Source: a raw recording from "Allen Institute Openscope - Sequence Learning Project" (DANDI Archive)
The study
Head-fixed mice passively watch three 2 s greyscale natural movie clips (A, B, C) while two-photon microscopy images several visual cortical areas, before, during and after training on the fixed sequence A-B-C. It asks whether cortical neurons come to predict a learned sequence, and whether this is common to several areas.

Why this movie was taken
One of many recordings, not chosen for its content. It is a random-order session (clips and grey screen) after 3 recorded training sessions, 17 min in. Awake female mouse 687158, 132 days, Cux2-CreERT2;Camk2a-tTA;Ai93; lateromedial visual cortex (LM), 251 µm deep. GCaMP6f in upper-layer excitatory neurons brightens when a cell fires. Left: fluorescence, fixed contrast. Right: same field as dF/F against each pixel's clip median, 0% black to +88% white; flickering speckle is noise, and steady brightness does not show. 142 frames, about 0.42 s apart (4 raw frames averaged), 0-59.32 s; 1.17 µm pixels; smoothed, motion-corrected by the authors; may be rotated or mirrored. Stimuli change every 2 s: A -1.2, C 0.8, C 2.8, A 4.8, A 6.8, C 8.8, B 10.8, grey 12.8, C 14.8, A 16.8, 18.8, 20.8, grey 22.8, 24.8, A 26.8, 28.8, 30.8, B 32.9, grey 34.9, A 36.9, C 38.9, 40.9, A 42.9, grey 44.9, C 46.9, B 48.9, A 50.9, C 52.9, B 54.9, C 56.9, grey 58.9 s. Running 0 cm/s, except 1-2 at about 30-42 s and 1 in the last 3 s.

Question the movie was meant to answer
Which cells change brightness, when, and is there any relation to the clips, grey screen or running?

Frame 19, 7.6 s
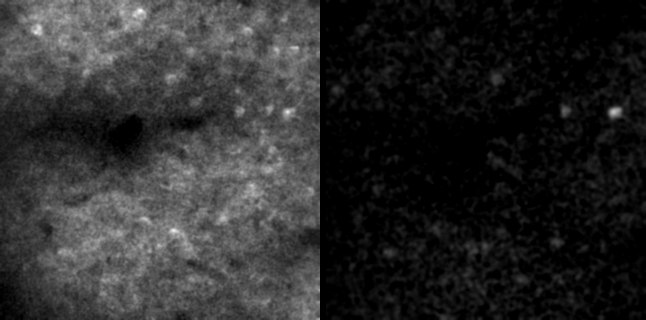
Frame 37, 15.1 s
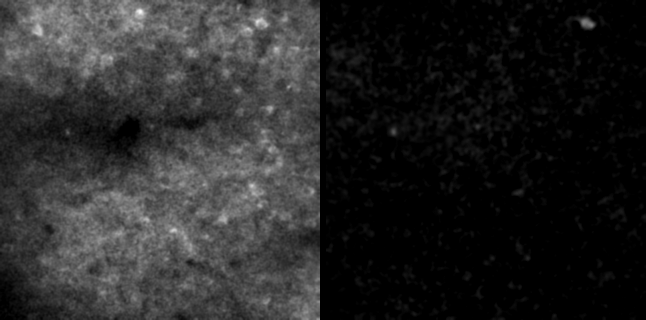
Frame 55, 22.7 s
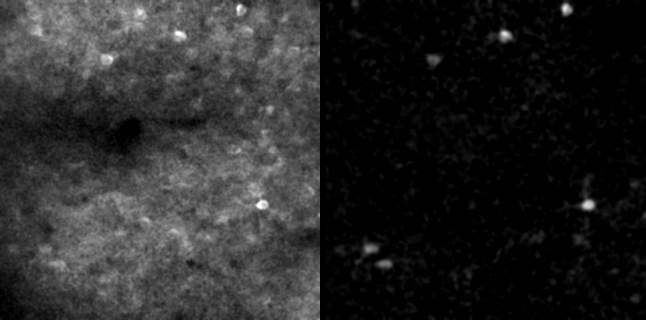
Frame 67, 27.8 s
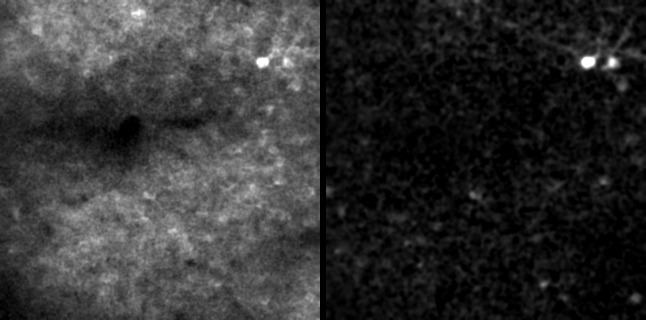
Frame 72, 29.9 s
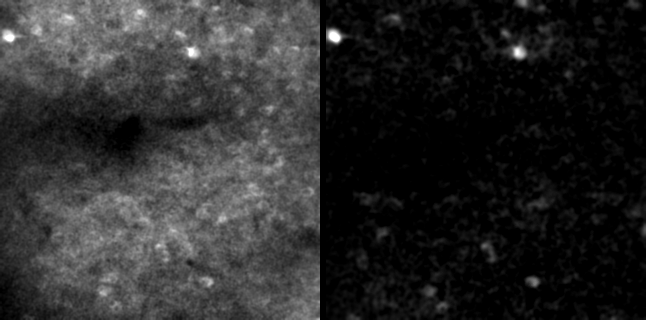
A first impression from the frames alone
The neuropil signal may rise in different tissue regions at different moments. The notes treat the haze as one shared signal. In the sheets it looks regional. It is raised mostly below the vessel shadow at 7.6, 28.6 and 32.0 s (at 32.0 s the opposite side stays dark), but above or around the shadow at 15.1 and 42.9 s. LM is retinotopic, so local contrast in a clip could drive different parts of the field in turn (inference). That would let neuropil carry spatial image content when single cells look unreliable. Alternatives are a tilted focal shift, blood-flow changes near the vessel, and higher dF/F noise in the dim shadow.

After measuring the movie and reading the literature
Background brain glow varies by region, barely by clip
The diffuse calcium glow between cells in this patch of mouse visual cortex mostly rises and falls as one, with about a third of its variation regional; the striking moments first noticed do not recur with the film clip, and a weak average link to the clips could not be pinned to the tissue, because movies of other mice matched it in part.

The diffuse glow between cells comes from axons, dendrites and out-of-focus cells. The first reader proposed that it is regional here, and that retinotopy might make it follow the clip.

The observation holds. With active cells masked, one component carries 72% of tile variance, and 30% remains after the global mean is removed. Independent pixels of a tile agree on that remainder at r=0.82, so it is not noise. Five of five named frames have the described sign; two (32.0 and 42.9 s) are strong and three are about 1 SD. Similar regional variance is present in 4 of 5 other movies and small in the AM movie. The left panel shows it, so the dF/F display did not create it, and a scan effect of frame averaging is excluded.

The interpretation does much less well. The named patterns do not recur at the same clip phase (mean r -0.02 to 0.15), and clip identity fails to predict single presentations (negative leave-one-out R2 in 3 of 3 sessions of this mouse). They are best read as activity unique to the moment.

On average, a faint clip-dependence exists. Residual maps are clip-locked within 4 of 5 other movies. Two of these show the same tissue (registration r=0.84 and 0.71), and mean maps for the same clip agree across days more than maps for different clips (0.23, p about 0.02), although 1 of 3 day pairs is significant alone. Maps from other days assign 35 of 73 presentations correctly against 24.6 by chance, but only 10 of 24 in the main movie. Shift, sharpness, dark tiles, nearby cells and 1/F structure do not remove the agreement; it rests on clip A against C and weakens with gentler filtering.

The decisive control went against tissue-anchoring. Movies of two other mice, on the same pixel grid, also match (0.134, p=0.003), and the match vanishes when maps are flipped. Part of the effect is therefore common to the field of view: a similar retinotopic layout, or an instrument effect locked to the stimulus. These data cannot separate them. Retinotopy itself was not tested, since no receptive-field map, clip images or z-stack were available.

The record reports nothing on this and no project paper was found. Mostly coherent, visually driven neuropil with slight stimulus-informative unevenness is known from V1 (PMC5519560). This is a new case of a known kind, from one LM field.

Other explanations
1. Field-fixed (instrument) effect locked to stimuli, such as screen light or plane cross-talk. For: other mice match at 0.134, and flips abolish this. Against: 1/F-mode, row and column removal leave both matches; a uniform light leak should live in the 1/F mode (inference). About 25% for the clip-locked part.
2. Similar retinotopic layout across mice. Same evidence; but one control is V1, whose map is mirror-reversed relative to LM (established knowledge). Untested, about 20%.
3. Dendrites and out-of-focus light of a few active cells. For: same-tile neuropil-soma r=0.21; below-minus-above r=0.49; f103 map r=0.53. Against: soma activity explains 14-20% of residual, and clip-locking survives its removal. Cells outside the plane unseen. About 25% as main source of the named events.
4. Tilt, focus or brain motion. For: 14% of residual vs 4% null; shift z-scores at f69 and f77 reach -2.7. Against: locking survives removal. No z-stack. About 10%.
5. Vessel or blood flow. For: mean maps often show the shadow opposite to the rest. Against: dropping the darkest half leaves 0.28, p=0.010. About 8%.
6. Dim-shadow noise. Rejected: split-half r at least 0.67. 7. Rolling scan of a global transient. Rejected: |r| at most 0.09.
8. Nonlinear gain differences for one global response. Removing five components leaves p=0.005 with grey included; not fully excluded.
9. Chance across many related tests: about 15-20% for cross-day locking.

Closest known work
Nearest: PMC5519560 (opened in passages), mouse V1 layer 2/3 neuropil with gratings. Same: neuropil mostly coherent across the field (noise correlation about 0.67 in quiet wakefulness, falling slowly over 200 um), visually driven, and stimulus decodable from patches through 'even a small amount of spatial inhomogeneity'. Differs: V1, gratings. Left as new: natural clips, LM, and size of the regional share; cross-day tissue anchoring is not established.
PMC7366664 (opened in passages): widefield GCaMP with natural movies, reliable pixel responses and uneven motion responses within areas. Differs: millimetre scale; two-photon neuropil is subtracted as contamination.
PMC8397750 (abstract only): V1 cell responses to natural movies across weeks; cells, not neuropil.
PMC5218535 (abstract only): retinotopic maps including LM; plausibility only.
PMC5823956 FISSA (abstract only): neuropil contamination and local removal.

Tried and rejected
Named frames as a recurring clip-phase pattern. Rolling-scan bands, shadow noise. Simple above/below gradient as the clip-locked part (p=0.23). Tissue anchoring as shown: my first reading, narrowed after the other-mouse control came out against it. Neuropil on one day vs soma maps on another: 0.068, p=0.066. Shifting the analysis window 0.5 or 1.0 s later scores slightly higher (0.271, 0.296), earlier lower (0.094, 0.017): fits a response lag, but clip phase is not sharply defined. Cross-day decoding of the main movie: 8, 12 and 10 of 24 (p=0.57, 0.053, 0.32). Not possible here: whole-session repeats, receptive-field maps, z-stack, clip pixels. A check failed on an import error.

